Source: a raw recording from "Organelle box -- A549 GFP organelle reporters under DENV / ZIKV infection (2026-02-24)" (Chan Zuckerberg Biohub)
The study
Live A549 human lung adenocarcinoma cells, each well carrying one GFP-tagged organelle marker, were imaged in 3D every 6 h on a spinning-disk confocal, in two uninfected wells, one with dengue virus and one with Zika virus.

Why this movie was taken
It is one of 8 dengue fields (well C1) with the MAP4 marker; 9 Zika fields (D1) and 18 uninfected fields (A1, B1) share its layout and fixed contrast. The collection allows organelles to be compared across conditions; this field was not chosen for what it shows. Left: GFP-tagged MAP4, marking microtubules, as a maximum projection that may not span the full cell depth (gamma 0.7; brightest parts can saturate). Right: label-free phase, one plane, reconstructed from brightfield. Four frames, at 0, 6, 12 and 18 h after the first; filming began a few hours after virus was added, exact delay and dose not given. 0.352 µm per pixel. No channel reports which cells are infected. Cells can move, divide or detach unseen between frames. Bleaching, drift and focus are uncorrected; fields of one well may overlap and are not independent replicates.

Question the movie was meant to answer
What, if anything, changes in the microtubule marker and in cell number, shape and appearance over 18 h in a dengue-exposed well, and does it differ from uninfected fields?

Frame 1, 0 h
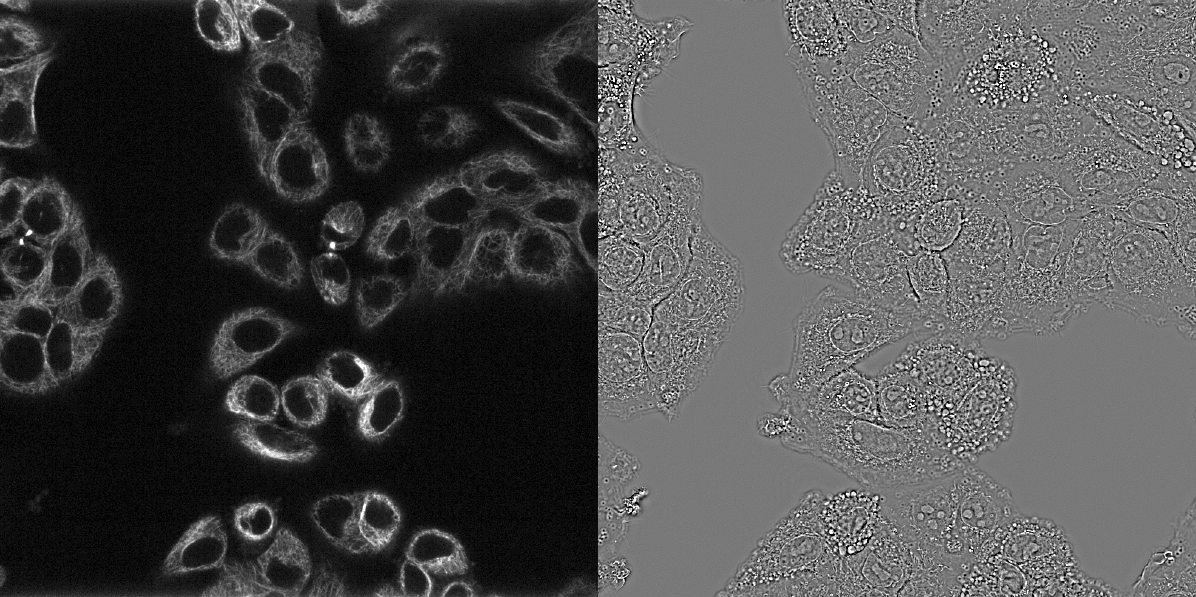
A549 cells, a lung epithelial tumour line, build microtubules that hold their shape, position organelles, carry vesicles and, at division, form the spindle. MAP4 binds along the microtubule lattice and stabilises it, so its GFP tag reports both the polymer and how much MAP4 is on it. Dengue replicates on remodelled ER membranes and depends on the host's trafficking; related Zika virus is known to gather microtubules into cages around its replication sites, so the question is whether a comparable rearrangement, or cell loss, develops here.

At this first time point the cells form cohesive islands with broad open space between them. Most hold a fine interphase mesh wrapped around a MAP4-free nucleus, while several compact cells carry thicker, brighter perinuclear bundles. Proliferation continues: two daughter pairs, one central and one in the left island, are joined by intense MAP4 spots, the packed microtubules of a midbody late in cytokinesis. Phase shows flat lamellae reaching beyond the MAP4 signal, probably because the projection misses thin basal cytoplasm or expression varies. Some cells are packed with refractile granules, perhaps lipid droplets or vacuoles. Neither these nor the dense bundles identify infection, since both could be ordinary variation among A549 cells.

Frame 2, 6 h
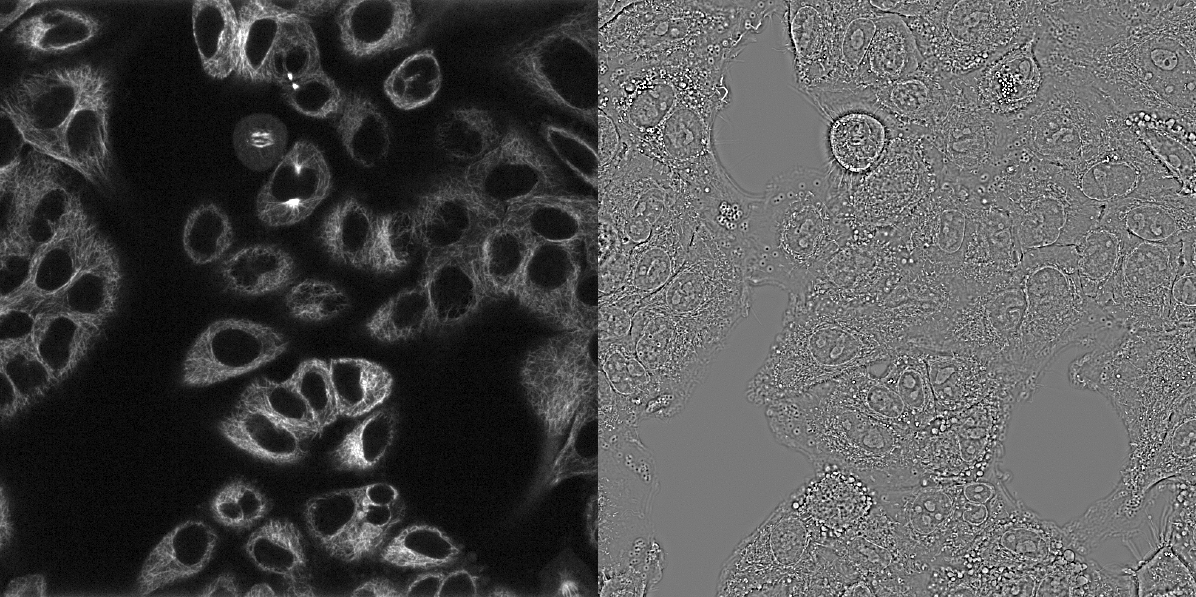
The population is still cycling and spreading, with no sign of a block 6 h on. At least three division stages coexist. One cell beside the upper gap has rounded up on retraction fibres, with MAP4 in a compact spindle about 9 µm long and a diffuse haze around it, as expected when the interphase array disassembles. Its neighbour is in prophase: two intense asters sit at opposite sides of a still MAP4-free nucleus, so its centrosomes have separated before nuclear envelope breakdown. Above them, a new pair is joined by midbody spots. A fourth cell, cut by the field's edge beside the gap that is closing on the right, holds a bright fan of MAP4 fibres in the same diffuse haze and is probably in mitosis too. The two earlier midbodies are gone, probably through abscission, and the likely central daughters have flattened and rebuilt a mesh.

Cells have advanced into the open space, raising coverage from about 73% to 88%; some have come in from outside the field, including one whose broad lamella carries fine, splayed microtubules, typical of spreading. The compact cluster has begun to flatten and most of its cells show a wider mesh, while those at its free edge keep dense MAP4 on one side of the nucleus. That could reflect a microtubule-organising centre, high expression or viral remodelling; because it was already there at 0 h, and uninfected cells show it as well, it is not a newly developed dengue response.

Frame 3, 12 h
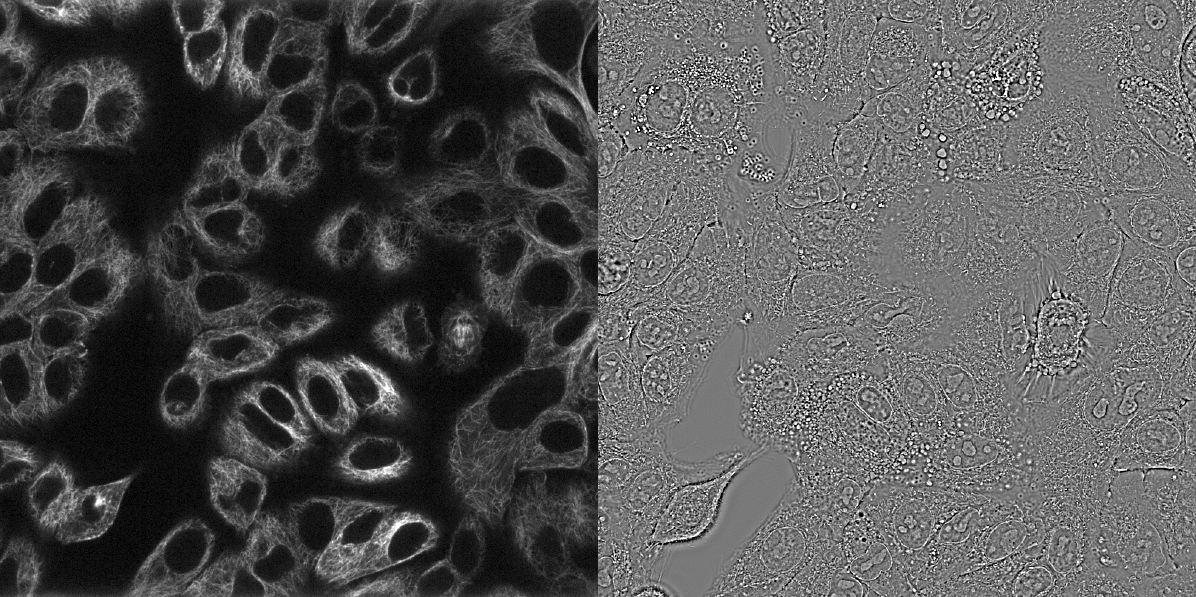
The population is closing its open space by spreading, migration and continued division, with no visible collapse of the microtubule network. Cells now cover about 98% of the field. A large cell at the right has pushed its lamella inward on long, curved, loosely spaced microtubules, which probably help deliver membrane and adhesion components toward the front. Its nucleus is about 27 µm long with several nucleoli, so it may be polyploid. In the one gap still open, toward the lower left, a spindle-shaped cell bridges the space with a single bright MAP4 focus at its nucleus, probably its centrosome.

The rounded and prophase cells seen at 6 h are gone. Interphase pairs now near that site are plausible daughters, though 6 h is too long to trace them. A different cell is now dividing, probably in anaphase: it is elongated and held by retraction fibres, with a bundle of MAP4 fibres in the clear zone between two bands of dense material, and fainter arcs of MAP4 beyond them. Cells therefore not only enter division but separate their chromosomes.

The compact cluster remains rich in MAP4, but more of its one-sided density has spread around the nuclei, which argues against a fixed cage there. Refractile granules now stand out in part of the cluster and in a cell near the top, but the field as a whole holds no more of them than at 0 h. Uninfected cells carry similar granules, so they are no sign of dengue by themselves; lipid storage or stress could explain them.

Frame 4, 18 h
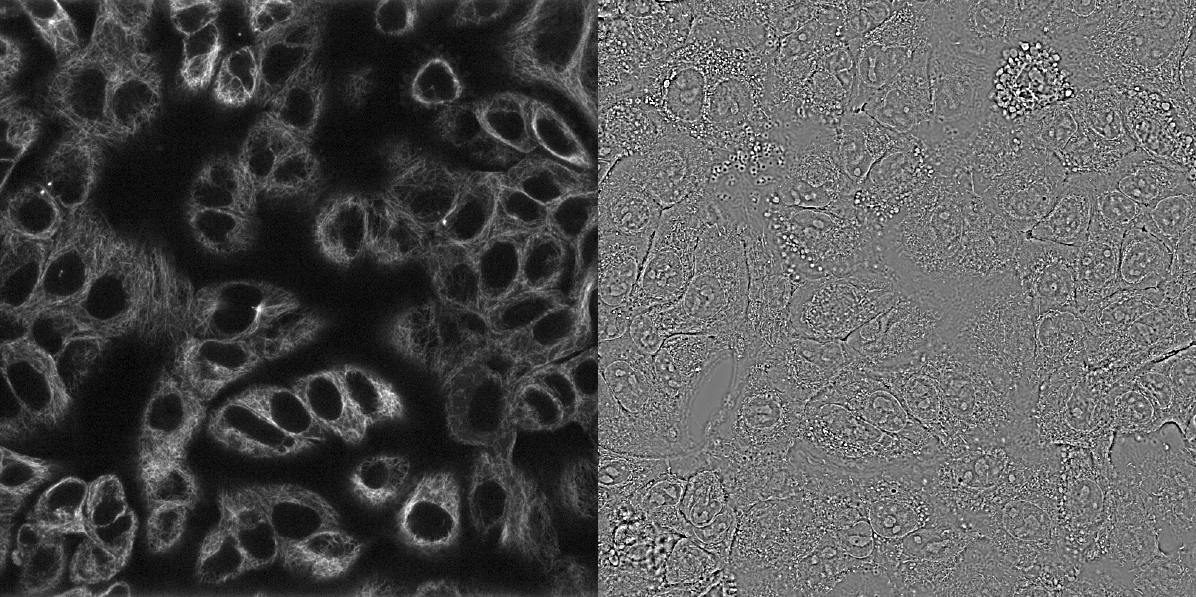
The population finishes the 18 h as a nearly continuous sheet that is still completing, and probably entering, division. The last sizeable gap has narrowed to a slit, and the cell in mitosis at 12 h has been replaced by interphase neighbours. Just above the compact cluster, a cell has gathered MAP4 into one intense aster against its nucleus, with microtubules radiating outward. Phase shows that nucleus as coarsely grainy without distinct nucleoli, much like condensing chromatin, so its centrosome is probably strengthening before mitosis, though no clear second pole is visible. Paired bright spots between two cells in the left island look like a midbody; a single spot in the right island could be a midbody remnant or a centrosome.

The cluster persists, but its thick bundles have loosened into a more even mesh as its cells spread, further weakening the case for viral cages. Timing fits: in earlier work dengue's compact perinuclear replication sites matured only by 48 h, against 24 h for Zika (PMC8699624). Where the large lamella lay at 12 h, a cell now holds only faint, hazy MAP4 with few resolvable filaments; this is one cell, and low expression or focus could explain it.

One granule-filled cell near the top has rounded, without a spindle. Its MAP4 still forms the ring around a MAP4-free centre that the cell there has had since 6 h, at similar brightness, so its array has not newly collapsed. Injury or detachment seems more likely than mitosis, but its cause is unknown. Overall, this field shows no general microtubule collapse or cell loss, and in that it resembles uninfected fields.

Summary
A549 cells use a MAP4-stabilised microtubule array to hold their shape, organise trafficking and spread, then dismantle it to build a spindle when they divide. At 0 h the cells formed islands separated by broad gaps, and two daughter pairs were joined by midbodies. By 6 h cells had advanced into the gaps. One rounded cell carried a spindle within diffuse MAP4, a neighbour had two prophase asters, another pair was joined by midbody spots, and a cell at the field's edge was probably in mitosis. At 12 h a large lamella with long, curved microtubules had moved inward on the right, and another cell was probably in anaphase. By 18 h phase showed a nearly continuous sheet, with a strong single aster and a probable midbody suggesting continued cycling. Throughout, most cells kept a fine mesh around a MAP4-free nucleus. The compact cluster's dense bundles, present from the start, loosened as its cells spread. One granule-laden cell near the top had rounded by 18 h.

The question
Within this field, coverage rises from about 73% to 88%, 98% and over 99%, an approximate count of nuclei rises by more than half, and cells divide or prepare to at every time point. Part of the gain is migration from outside the field. There is no field-wide loss or bundling of microtubules, and mean MAP4 signal within labelled areas falls only about 6%. Four uninfected fields behave alike: coverage rises from 51–75% to 76–100%, MAP4 signal changes by −10 to +3%, and they too contain mitoses, granule-filled cells, one-sided dense MAP4 and lobed MAP4-free areas. So I find no difference attributable to dengue here, though a few fields from single wells could hide a modest or rare effect.

This does not show that the cells escaped infection. Infection is unmarked, and in another study A549 cultures that were 100% dengue-positive showed no obvious change in morphology at 28 h (PMC3966871). Dengue's compact replication sites also appear to mature later than Zika's (PMC8699624). Small rearrangements could escape a partial projection, and cells lost between frames would go unseen.

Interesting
First, a granule-filled cell occupies nearly the same place near the top from 0 h, has a MAP4 ring from 6 h, and rounds by 18 h. I am moderately sure it is one cell. Chronic stress before detachment is possible, but death is not shown and granular cells occur without virus. Faster imaging with lipid, caspase and dengue NS3 labels would test this.

Second, a neighbouring field of the same dengue well holds rounded cells with diffuse MAP4 and no visible spindle at 6–18 h, and a shrunken, intensely MAP4-bright cell at 18 h. An uninfected field also has one rounded, spindle-free cell at 12 h, so early mitosis or ordinary death could explain some. Whether such cells are commoner with dengue needs counts over all fields plus an infection marker.

Third, phase shows cytoplasm filling much of the space between MAP4 arrays at 18 h. MAP4 may be sparse on peripheral microtubules, or thin basal layers and weakly expressing cells may be missed. Uninfected fields show the same mismatch, so it is probably not viral; full-depth stacks with tubulin staining would separate these.

Fourth, some cells have divided or lobed MAP4-free regions, for example near the lower edge at 6 h and in the lower-left group at 18 h, and one cell at 12 h has a giant nucleus. In the 6 h cell, phase shows separate rounded, outlined bodies with nucleolus-like contents beside a normal nucleus, which suggests extra or small nuclei from faulty division. I hold this with low to moderate confidence, and a DNA label would decide.

